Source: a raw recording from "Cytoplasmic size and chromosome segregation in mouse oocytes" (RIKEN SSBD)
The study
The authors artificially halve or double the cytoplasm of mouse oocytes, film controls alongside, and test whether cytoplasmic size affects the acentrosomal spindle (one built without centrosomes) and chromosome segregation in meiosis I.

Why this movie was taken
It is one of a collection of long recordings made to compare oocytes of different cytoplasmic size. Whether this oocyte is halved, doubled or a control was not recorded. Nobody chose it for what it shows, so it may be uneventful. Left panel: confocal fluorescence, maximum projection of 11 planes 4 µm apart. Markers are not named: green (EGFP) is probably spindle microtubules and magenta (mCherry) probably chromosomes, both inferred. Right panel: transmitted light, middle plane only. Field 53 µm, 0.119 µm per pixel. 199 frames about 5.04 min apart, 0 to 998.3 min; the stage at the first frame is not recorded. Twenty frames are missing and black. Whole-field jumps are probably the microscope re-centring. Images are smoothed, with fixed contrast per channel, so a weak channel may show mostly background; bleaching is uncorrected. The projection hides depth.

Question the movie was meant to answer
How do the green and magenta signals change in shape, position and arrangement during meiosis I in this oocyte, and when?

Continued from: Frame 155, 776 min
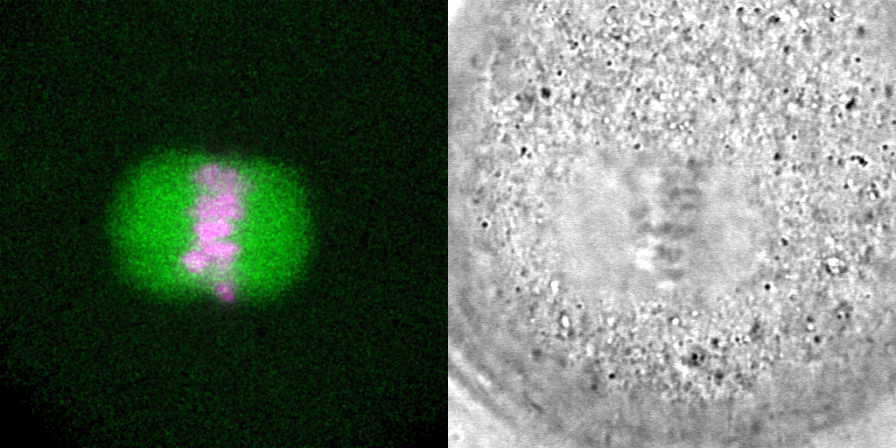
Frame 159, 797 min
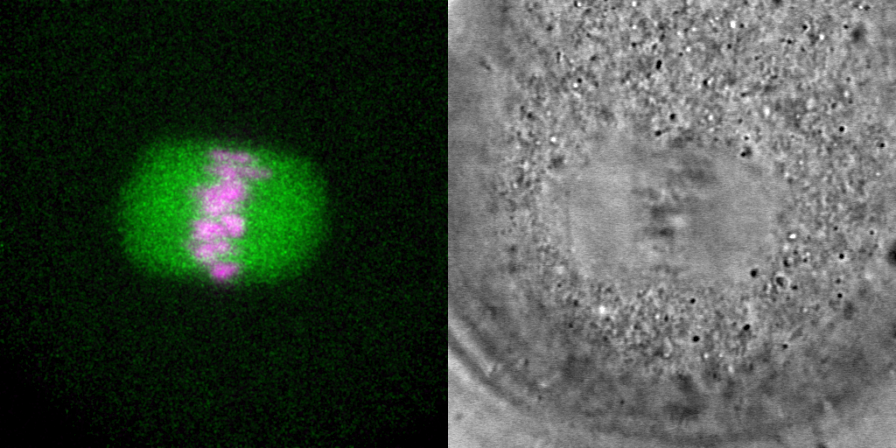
The oocyte remains in metaphase I about 12.8 h after germinal vesicle breakdown, its homologues probably under tension but still joined. From 787 min the plate resolves into distinct bodies, several paired or drawn out as axial bars, and transmitted light shows similar bars across the equator. This fits bi-oriented bivalents pulled from both poles. The bodies stay in one band about 6–7 µm deep, with no two sets moving apart, so the clearer pairing may partly reflect focus rather than greater stretch.

Alignment is still being adjusted at both margins. The compact bivalent at the microtubule edge draws in almost flush and lies more along the axis by 797 min, suggesting improved attachment. At the dimmer margin, one bivalent extends a few micrometres toward a pole from 781 min onward, perhaps under uneven pulling or with an attachment still being corrected. Such imperfect alignment could help sustain checkpoint signalling, though this movie does not measure it.

The spindle holds at about 25 by 17–18 µm, with blunt poles and no clear approach to the cortex.

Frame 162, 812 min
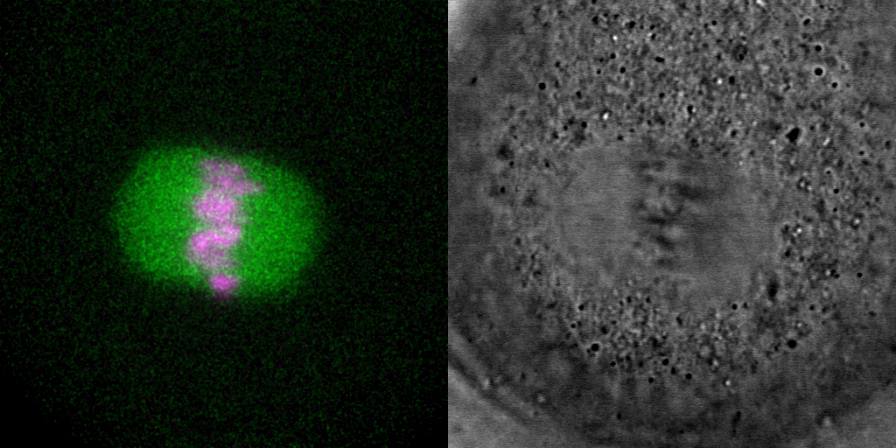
The oocyte is still in metaphase I about 13 h after germinal vesicle breakdown, its homologues probably joined and under opposing tension. Plate and spindle tilt together by roughly 10°, mostly by 802 min, so the whole structure turned or the oocyte rolled. The central bivalents merge into overlapping clusters, but their band stays about 6–7 µm deep with no two sets parting, and transmitted light still shows axial bars. The pairing seen at 797 min therefore depended partly on viewing angle or focus.

Both margins remain imperfect. The compact bivalent is again separated from its neighbours by a small gap, clearest at 807 min, and protrudes where the microtubule outline is notched, so its inward move was not lasting. The bivalent stretched poleward at the opposite margin blurs at 807 min but reappears by 812 min, favouring a brief depth change over congression. Weak or uneven attachments could explain both, and might help delay anaphase. The spindle remains about 25 by 17–18 µm.

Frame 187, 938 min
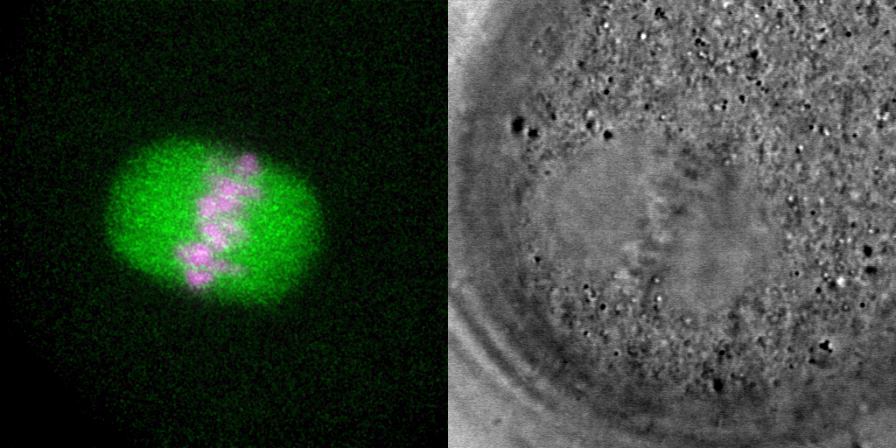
The oocyte remains in metaphase I about 15 h after germinal vesicle breakdown, keeping its homologues together while its spindle slowly gains microtubules and length. The microtubule marker brightens by roughly a quarter between 812 and 938 min, while the chromosome marker and the cytoplasm hardly change. Net polymerization is therefore likelier than a shallower position or less bleaching. The spindle lengthens gradually, by about 1 µm to 25–26 µm, stays about 18–19 µm wide and keeps blunt poles. With the homologues together, this is growth of a metaphase spindle, not anaphase elongation.

Plate and spindle swing together by roughly 20–30° by 877–887 min, then return by 918 min, consistent with spindle turning or oocyte rolling. The central band stays about 6–7 µm deep, and no two sets part.

The compact margin bivalent rejoins its neighbours by 832 min, but the margin is uneven again at 938 min, where a faint arm reaches a few micrometres poleward. At the opposite margin, a similar extension is thin and sharp at 877 min but blunt later. Uneven pulling or attachment correction is plausible, and prolonged checkpoint signalling could explain the delay, although neither is measured.

The granule layer between one pole and the oocyte edge looks thinner by 938 min, but the spindle's depth is unknown and rolling or focus could produce this.

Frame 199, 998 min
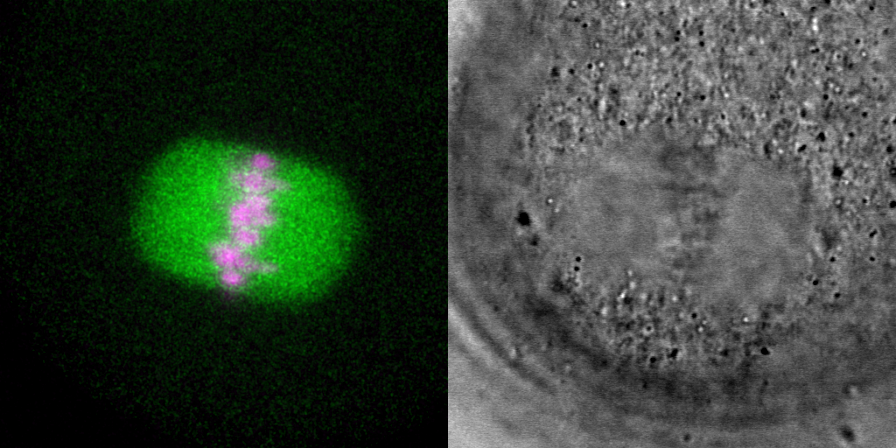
The oocyte ends the recording still in metaphase I, about 16 h after germinal vesicle breakdown, with no anaphase or polar body. Its presumed bivalents stay in one band, mostly about 5–7 µm deep, and axial bars persist in transmitted light, so homologues are probably still joined and under tension. Plate and spindle swing together to nearly upright by 948–958 min, then return by 968–998 min.

The poleward arm at one margin is lost from view at 958 min, when the plate looks tightest, but is visible again by 973 min and sharp at 988–998 min. Its return alongside the earlier orientation favours changing view over congression and relapse. It could be a bivalent under uneven pull, and such attachments might sustain checkpoint signalling, though neither is measured.

The spindle keeps lengthening slowly, to about 26–27 µm, continuing the gain of the previous two hours. Without chromosome separation this is not anaphase elongation; continued microtubule growth or sliding is more likely. The pole comes no closer to the oocyte edge in this view, but the spindle's position in depth cannot be read, so a cortical location is neither shown nor excluded.

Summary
A mouse oocyte builds its meiosis I spindle without centrosomes, so microtubules grow around condensed chromosomes and organize into two poles. This oocyte began with an intact germinal vesicle, which broke down between 25 and 30 min. The presumed microtubule marker was clear among the chromosomes by 50 min and formed a ball, whose core reached nearly full brightness by about 106 min. By about 121 min, most presumed bivalents (paired homologues) were spread over its surface as a shell, probably pushed outward by chromosome-bound kinesins.

The ball persisted until about 257–277 min, then lengthened into a blunt bipolar spindle of 26–28 µm by 292 min, as the bivalents gathered into a loose belt. The belt tightened unevenly to about 5–7 µm deep, while axial bars in transmitted light suggested homologues under tension but still joined.

The spindle shortened to about 24 µm, held there for hours, then grew slowly from about 24–25 to 26–27 µm over the last 2.5 h as its microtubule marker brightened. Anaphase and a polar body were never seen, about 16 h after nuclear breakdown.

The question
The movie answers this partly. Chromatin collapses around 30 min, and microtubules fill the mass by 91–106 min. The bivalents form a shell, shown at 242 min, before the ball elongates and they move to the equator, shown at 272–292 min. They remain a metaphase-like plate, seen obliquely at 429–444 min and more compactly at 676 and 998 min. Assembly and its timing are therefore clear to within a few frames.

Segregation is not answered because none occurred. Marker identities are inferred, while projection, oocyte rolling and missing frames limit tracking and bivalent counts. Spindle position is only half answered: no sideways approach to the cortex is seen, but the focused, granule-filled disc around the spindle shrinks to about 24 µm in radius inside a blurred rim. If that reflects a focal plane far from the equator, the spindle may lie within roughly 10 µm of the cortex in depth. The early outline suggests an oocyte about 75–80 µm wide, close to two others in the collection and wider than a small one of nearly 60 µm, so it is probably not halved. That estimate rests on a partial arc, and one oocyte cannot show an effect of cytoplasmic size.

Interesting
First, the oocyte held a metaphase-like state for roughly 11 h after becoming bipolar, whereas two others in the collection entered anaphase about 7.5 and 8.7 h after breakdown. Absence of anaphase is certain within the recording; the cause is not. Persistent checkpoint signalling, weak APC/C activation or light stress could explain it. Following securin or cyclin B1 destruction, inhibiting Mps1 and imaging siblings at lower light would separate these.

Second, the ball lasted over 3.5 h, then elongated within about 20–35 min. Those same two dividing oocytes also kept a ball for about 3.5 h, so this step was at most slightly slow and the fault probably lies later. In other mouse oocytes KIF11 (kinesin-5) drives this elongation, and halving its dose impairs it and delays or blocks anaphase (PMC12457643). I am fairly confident of the timing, less of the mechanism. Graded kinesin-5 inhibition with labelled organizing centres could test it.

Third, bivalents at the plate margins repeatedly protruded past the microtubules or reached poleward, even late. With too little KIF11, outer bivalents fail to stretch while inner ones do (PMC12457643), and a single bivalent can keep the checkpoint active in a half-sized mouse oocyte (PMC3220673). Weak or uneven attachments at the margin could therefore sustain the delay. Confidence is moderate for the protrusions and low for the link, since tilt changes the view. Three-dimensional kinetochore tracking, cold-stable fibre staining and Mad2 imaging in oocytes of known size could test it.

